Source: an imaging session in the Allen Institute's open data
# Motor cortex followed the lick while photon noise moved the spout

One neuron in a mouse's motor cortex was given control of a water spout. Over a quarter of an hour the spout was made more than six times less sensitive to that neuron, yet the mouse collected water on 88 of 89 trials. It looks like mastery of a brain–computer interface. But a perfectly steady cell of the same brightness would have done as well, because the random flicker of its light was enough to bring the spout in.

The session therefore became a different experiment: what does superficial motor cortex do while a reward approaches almost by itself? Most of the recorded cells brightened slowly before the mouse licked, and three switched on sharply with the lick. About half of the slow build-up was recovery from a dip that followed the previous bout of licking. The chosen neuron had one of the largest build-ups, but gave only weak signs of learning.

## The circuit and the experiment

Layer 2/3 of motor cortex combines input from sensory cortex, frontal cortex and thalamus, and passes it to the deeper neurons that command movement. Its cells are active both before and during actions, and their connections change with practice. An interface tests that flexibility by making reward depend on one cell, the conditioned neuron. In published work with this task, conditioned neurons raised their activity within tens of trials, more than their neighbours did, and brief bursts produced most of the spout's travel in the last second before reward (Daie and colleagues, 2026, bioRxiv preprint).

Here, 17 hand-picked cells were imaged 58 times a second, 120 µm deep in primary motor cortex, probably near the top of layer 2/3. The mouse was a head-fixed adult male, six days into water restriction and so probably early in training. It carried a Cas9 gene-editing transgene and had received virus injections whose contents are not recorded. The cell type and any genetic manipulation are therefore unknown, and I assume the green signal reports calcium. Each "cell" is a small patch of the image that also collects light from surrounding axons and dendrites, the neuropil.

A sound began each trial. Whenever the conditioned neuron's brightness exceeded a threshold, the spout could step towards the mouth, and brighter signals made it step faster. If it covered 6 mm within 10 seconds, the next lick released water. The next trial began only after the neuron had been briefly quiet. The gain from brightness to speed was cut four times, 6.6-fold in all. All measurements below come from this one session.

## Noise was enough to earn the water

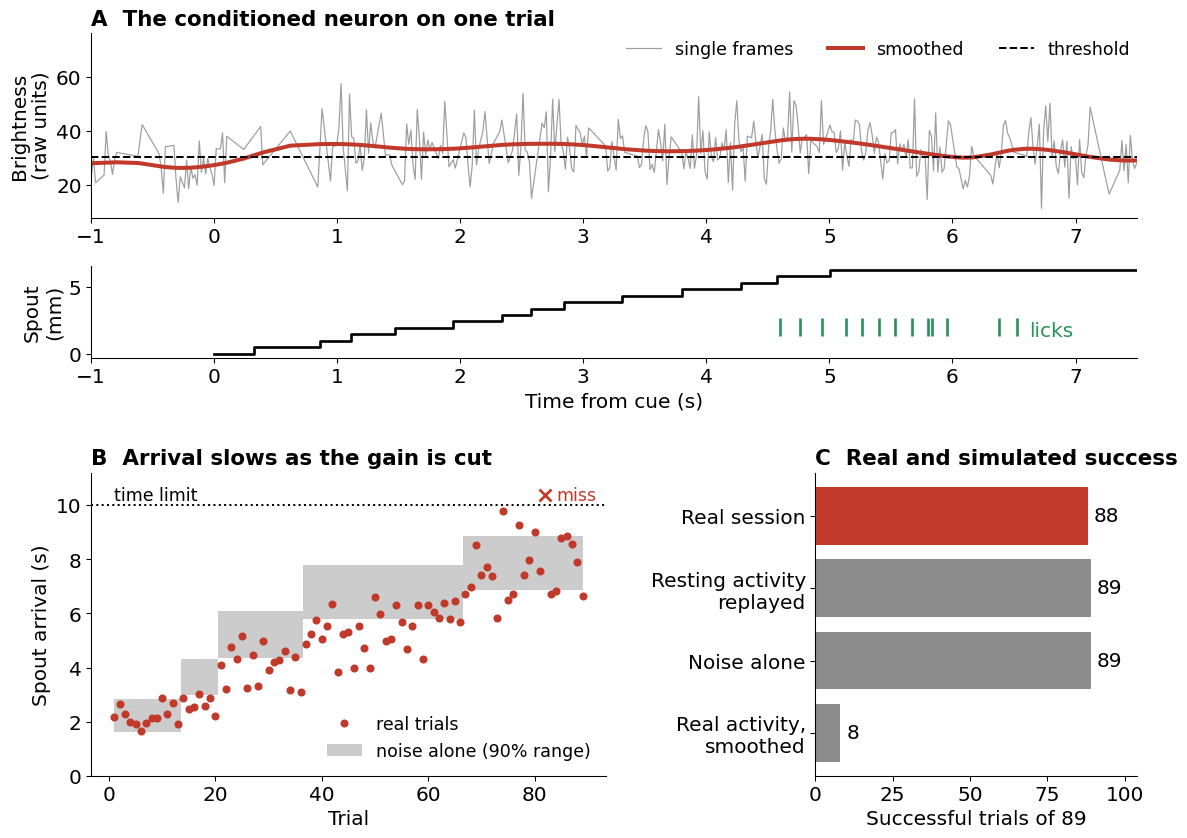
The conditioned neuron sat almost exactly on its threshold. Between trials its brightness averaged 30.1 units, against a threshold of 30.5, and single frames scattered around that level with a standard deviation of 7.6. This flicker made up 83% of the signal's variance. Across the 17 cells its variance grew in proportion to brightness, as expected when a detector counts few photons.

The spout responded to the flicker. Its steps followed single bright frames from the conditioned neuron by about 20 milliseconds, so it crept forward steadily instead of lunging (panel A). Each cut in gain slowed the creep, and the typical approach lengthened from 2.1 to 7.5 seconds (panel B).

A simulated spout driven by the real signal reproduced the arrival times with a median error of 0.2 seconds, which makes it possible to ask what the neuron contributed (panel C). A constant between-trial brightness plus noise succeeded on all 89 trials. So did the cell's resting activity from before the task. The real activity, smoothed over about half a second to remove the flicker, succeeded on only 8.

Two things turned flicker into travel. Upward flickers advanced the spout while downward ones cost nothing. And, judging by the timing of its steps, the spout did not average: one frame triggered a step if it was bright enough for the time elapsed since the last. Had speed simply followed brightness above threshold, noise would have succeeded on only 18 trials.

The neuron still mattered a little, bringing the spout in a median 0.8 seconds sooner than noise alone. But its activity affected when water came and hardly whether it came, which leaves a weak signal for learning.

The mouse's licking did change. Its tongue touched the spout before the approach was complete on 3 of the first 13 trials and on 18 of the last 22 rewarded ones. This may be learned anticipation, although a slower spout also spends longer within reach.

## The conditioned neuron brightened, then faded

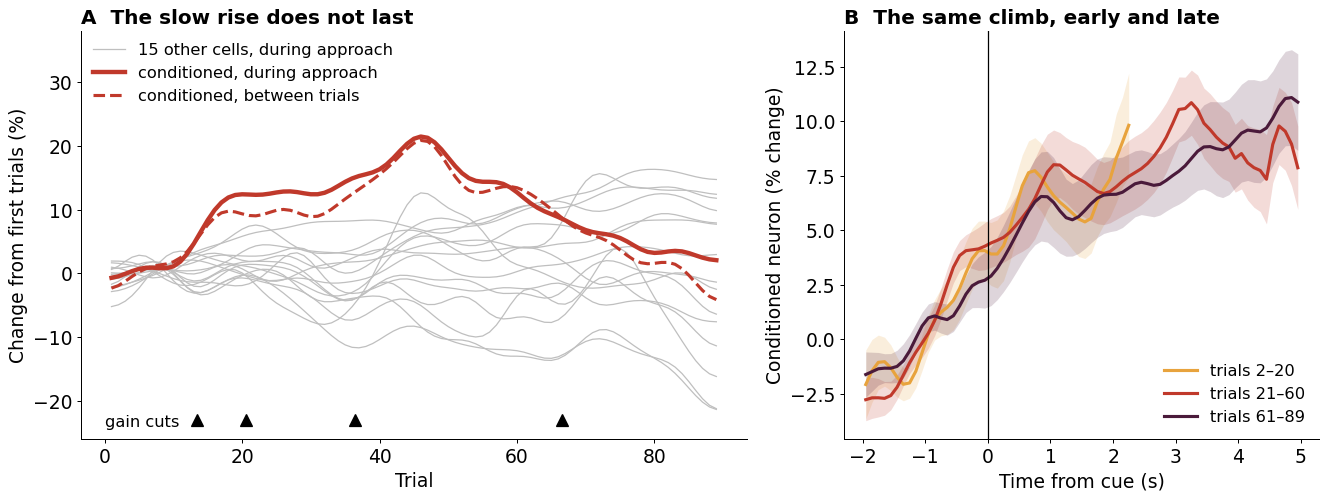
Around the first cut in gain, the conditioned neuron became brighter (panel A; triangles mark the cuts). During the approach it stood 13% above its starting level on trials 14–20, and 17% above it on trials 37–60. By then, 15 of the other 16 cells had changed by between −11% and +8%. The remaining cell, described below, was erratic. Slow movement of the brain accounted for only 1% of the conditioned neuron's slow variation. The rise was useful, too: had the cell kept its initial activity, later approaches would have taken about 1.5 seconds longer.

That resembles the selective increase reported in other mice, but three observations argue against a learned command. First, the cell brightened just as much between trials, by 16%, when brightness earned nothing and could delay the next trial. Second, the rise mostly restored the level it had shown at rest before the task. Third, it faded to 4% over the last 20 trials, when the gain was lowest and activity would have helped most.

Within trials, the cell followed the same course early and late (panel B). Shortly after the cue it was about 6% brighter than between trials, both in the first 13 trials and in the last 23. Its rise in the final second of approach did not grow either (rank correlation with trial number, −0.04).

One observation hints at more. The cell produced eight large calcium transients, 32–64% above baseline, that the other cells' activity could not account for. All eight fell between the cue and the collection of water, a period that filled 60% of the session, and five came after trial 70. These could be the beginnings of burst-like control. But three peaked after the spout had arrived, too late to help, and so few events cannot establish it.

The slow rise and fall might reflect a change in the cell's steady input or excitability. Whether reward caused it is unknown, and the other cells drifted nearly as far in the end, by −13% to +15% over the last 20 trials. Bright cells tended to brighten and dim ones to dim, which suggests that some of the drift was optical.

## Most cells recovered from one bout and rose before the next

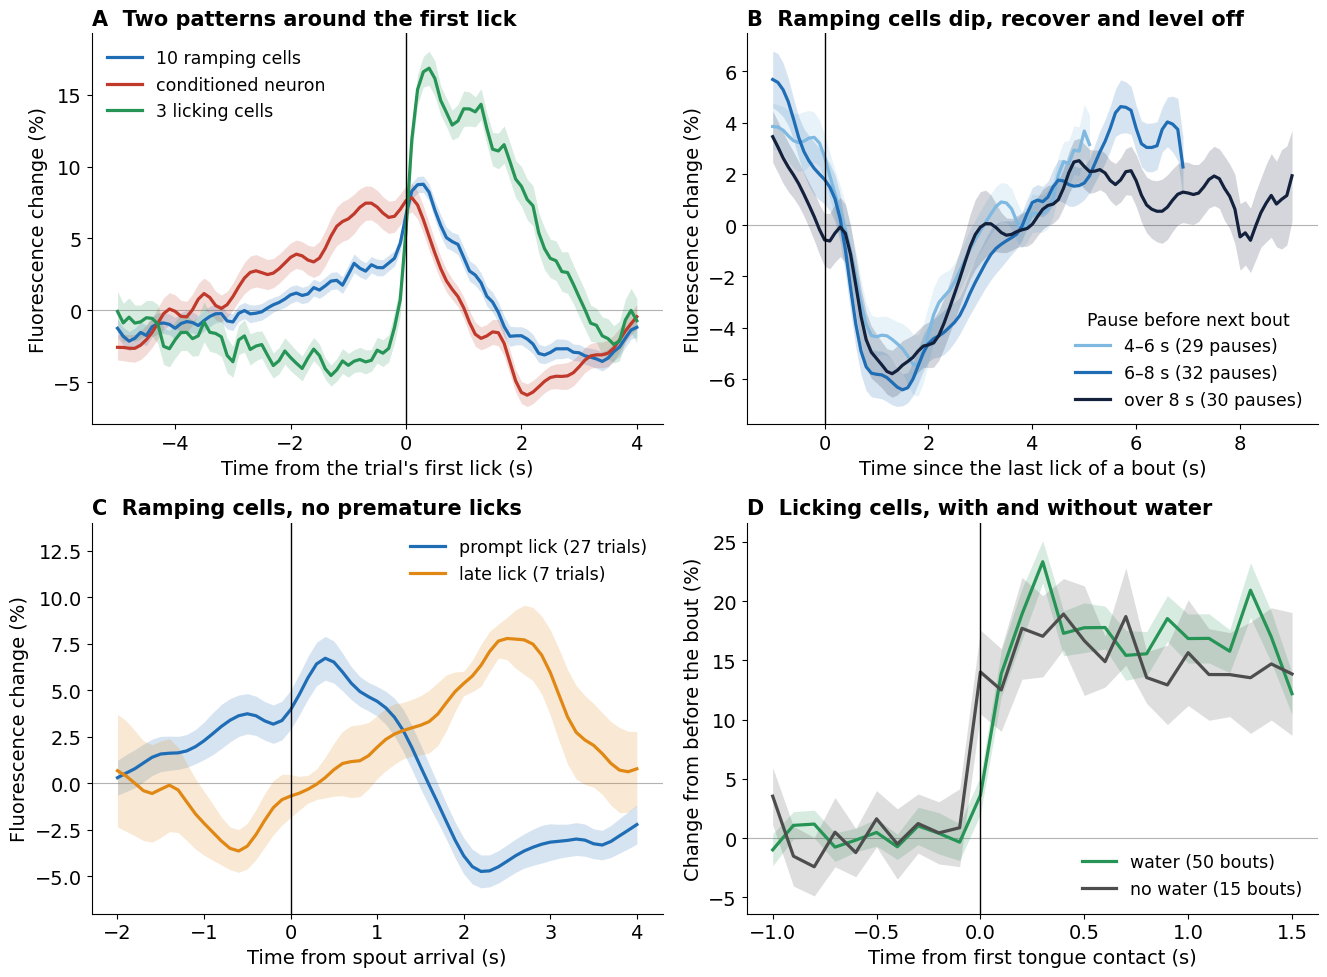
Twelve of the 17 cells brightened during the approach, before the tongue had touched anything. Each exceeded what randomly shifted timing produced (p < 0.01), and the pattern across cells repeated between odd and even trials (correlation 0.88). The conditioned neuron rose by 11% from its between-trial level. Ten others, here called the ramping cells, rose by 4–10%, averaging 6% (panel A). The twelfth was the erratic cell. The conditioned neuron was thus a strong example of a common pattern.

Much of this ramp looked back to the previous drink. About 1.5 seconds after a bout of licking ended, the ramping cells were 5% below their running baseline. They then climbed at 2.6% per second until about five seconds had passed, and levelled off. The course was much the same whether the next bout came after five seconds or after more than eight (panel B). Because the cue typically came less than four seconds after a reward, this recovery overlapped the approach. It accounted for about half of the ramp, in the conditioned neuron as well.

A smaller part looked forward. At the same time since the last lick, the ramping cells were 2.7% brighter when a new bout was about a second away than when none was near (95% interval, 1.5–4.2%). The conditioned neuron was 5.5% brighter.

That extra rise could represent the nearing spout or the coming action. On 65 trials the mouse licked within half a second of arrival, but on 17 it left the spout untouched for more than 1.5 seconds, typically 3.5. When the spout arrived, the ramping cells were 5.9% above baseline on prompt trials and only 0.2% on late ones. They then climbed to 4.7% in the second before the late lick.

Licking itself contributes to that contrast. The mouse was already licking on 38 of the prompt trials, and had just finished a premature bout on ten of the late ones. On the remaining trials the cells stood 3.9% above baseline at arrival when the lick was prompt, and 1.1% below it when the lick was late (panel C). This hints that they follow readiness to act more than a nearby spout. But it rests on seven late trials, and was not reliable once recovery was allowed for (p = 0.3).

The ramp was a poor clock. During the approach, spout position and time since the previous lick each predicted about 10% of the group's variance on held-out trials, and time remaining until the lick only 5%. In mice trained to time their licks, by contrast, frontal cortical activity stretches and shrinks to fit the interval (Yang and colleagues, 2025, Nature).

Ramps in visual and parietal cortex can arise from recovery after a stimulus, without any prediction (Huang and colleagues, 2026, Science Advances). My guess is that here a shared input related to readiness, posture or arousal rides on top of such a recovery.

## Three cells signalled licking, with or without water

Three cells that did not ramp behaved quite differently. They stayed dim during the approach and jumped by 13–23% when a bout of licking began. Their joint signal took off within about 50 milliseconds of the first tongue contact and peaked 0.3 seconds after it. It rose on 95% of 131 bouts. Eight other cells had proportionally smaller responses at the start of licking. The conditioned neuron had none, and it dimmed by about 5% while the mouse drank.

Water made no detectable difference to the size of the jump (panel D above). The three cells rose by 19% in 50 bouts whose first lick was rewarded, and by 18% in 15 premature bouts that earned nothing. They therefore followed the action more than its outcome, though their timing cannot separate a motor command from feedback from the jaw and tongue. The signal need not be specific to the tongue: the same cells brightened by 22–30% during the largest brain displacements, which may mark body movements or may be an optical effect.

A few cells were enough to tell licking from not licking in held-out half-second periods. On a scale where 0.5 is chance and 1 is perfect, a typical single cell scored 0.64, three random cells 0.80 and all 17 cells 0.89. The best licking cell reached 0.84 alone. The spout was much harder to read: the 16 unconditioned cells together predicted only 8% of the variance in its position. This small sample said far more about the animal's action than about the device.

## The dip after drinking may be partly mechanical

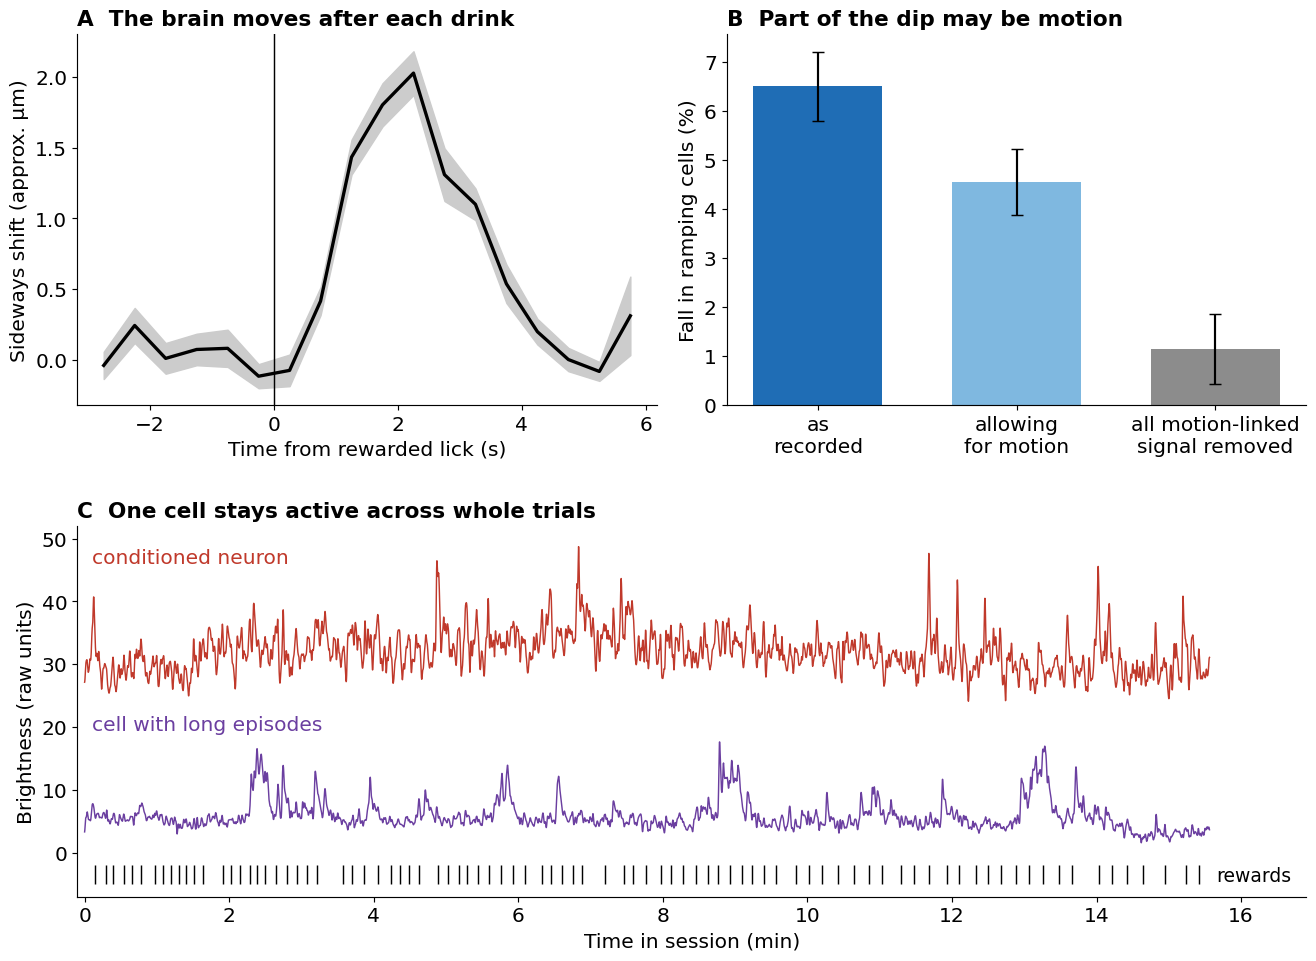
Two to three seconds after reward, the ramping cells had fallen about 6% from their level before licking began, and the conditioned neuron 11%. This looks like a circuit being reset after success. But a somewhat smaller dip also followed bouts that earned nothing. And after each drink the brain slid sideways by roughly 2 µm, peaking at two seconds and returning by about five (panel A). Such a shift can move a bright cell partly out of its measured patch.

Allowing for motion alongside the task events reduced the ramping cells' fall to 4.6%. Removing everything that covaried with motion left only 1.1% (panel B). That harsher adjustment also discards real activity that accompanies movement, so the neural part is uncertain. The ramp is affected as well, because it starts from the dip. It shrank from 6% to 4.9% under the milder adjustment and to 1.7% under the harsher one. Only three cells, including the conditioned neuron, still ramped reliably after the harsher adjustment.

Two results survived even that test. The licking cells still jumped by 12%, and their onset came about a second before the main displacement. The ramping cells were still 2.3% brighter just before a bout than recovery alone would predict.

Blood flow is a further candidate for the dip. Changes in blood vessels alter even activity-independent fluorescence in two-photon recordings, by amounts comparable to average calcium responses (Yogesh and colleagues, 2025, eLife). Nothing measured here separates that effect from inhibition or a loss of excitatory drive.

## A shared background, and one cell on its own schedule

Much of the activity was collective. With photon noise discounted, one pattern common to the cells accounted for 48% of their variance. The pairs that fluctuated together during the task tended to be those that had done so in two minutes of rest beforehand (correlation 0.68 across pairs, p < 0.001). The three licking cells were already more closely coupled at rest than a typical pair, 0.42 against 0.26, and reached 0.65 in the task.

The task therefore seems to have engaged an existing arrangement. Shared inputs could produce it, but so could shared neuropil or similar sensitivity to motion. Only about a third of the cells produced more than a handful of large transients of their own, so the small ramps may belong as much to the surrounding axons and dendrites as to individual cell bodies.

The dimmest cell was the clearest exception (panel C). Four times, three to four minutes apart, it entered an episode lasting 13–26 seconds and reached 2.3–3.1 times its usual brightness, although the added light was no more than in the conditioned neuron's brief transients. Each episode ran through one to three rewards. One of the ramping cells had a single episode of similar length.

The dim cell had a modest response to the cue, but task events predicted essentially none of its overall variance. Its slow fluctuations were only weakly related to brain motion or to any other cell, with no correlation above 0.3.

Such episodes could come from prolonged firing under a slow modulatory input, or from calcium released inside the cell. Both are guesses, and no pupil measurement was available to test a link with arousal. They do show that one patch of this layer, perhaps a single cell, can stay active through a whole cycle of waiting and drinking, while most of the others follow each bout of licking.

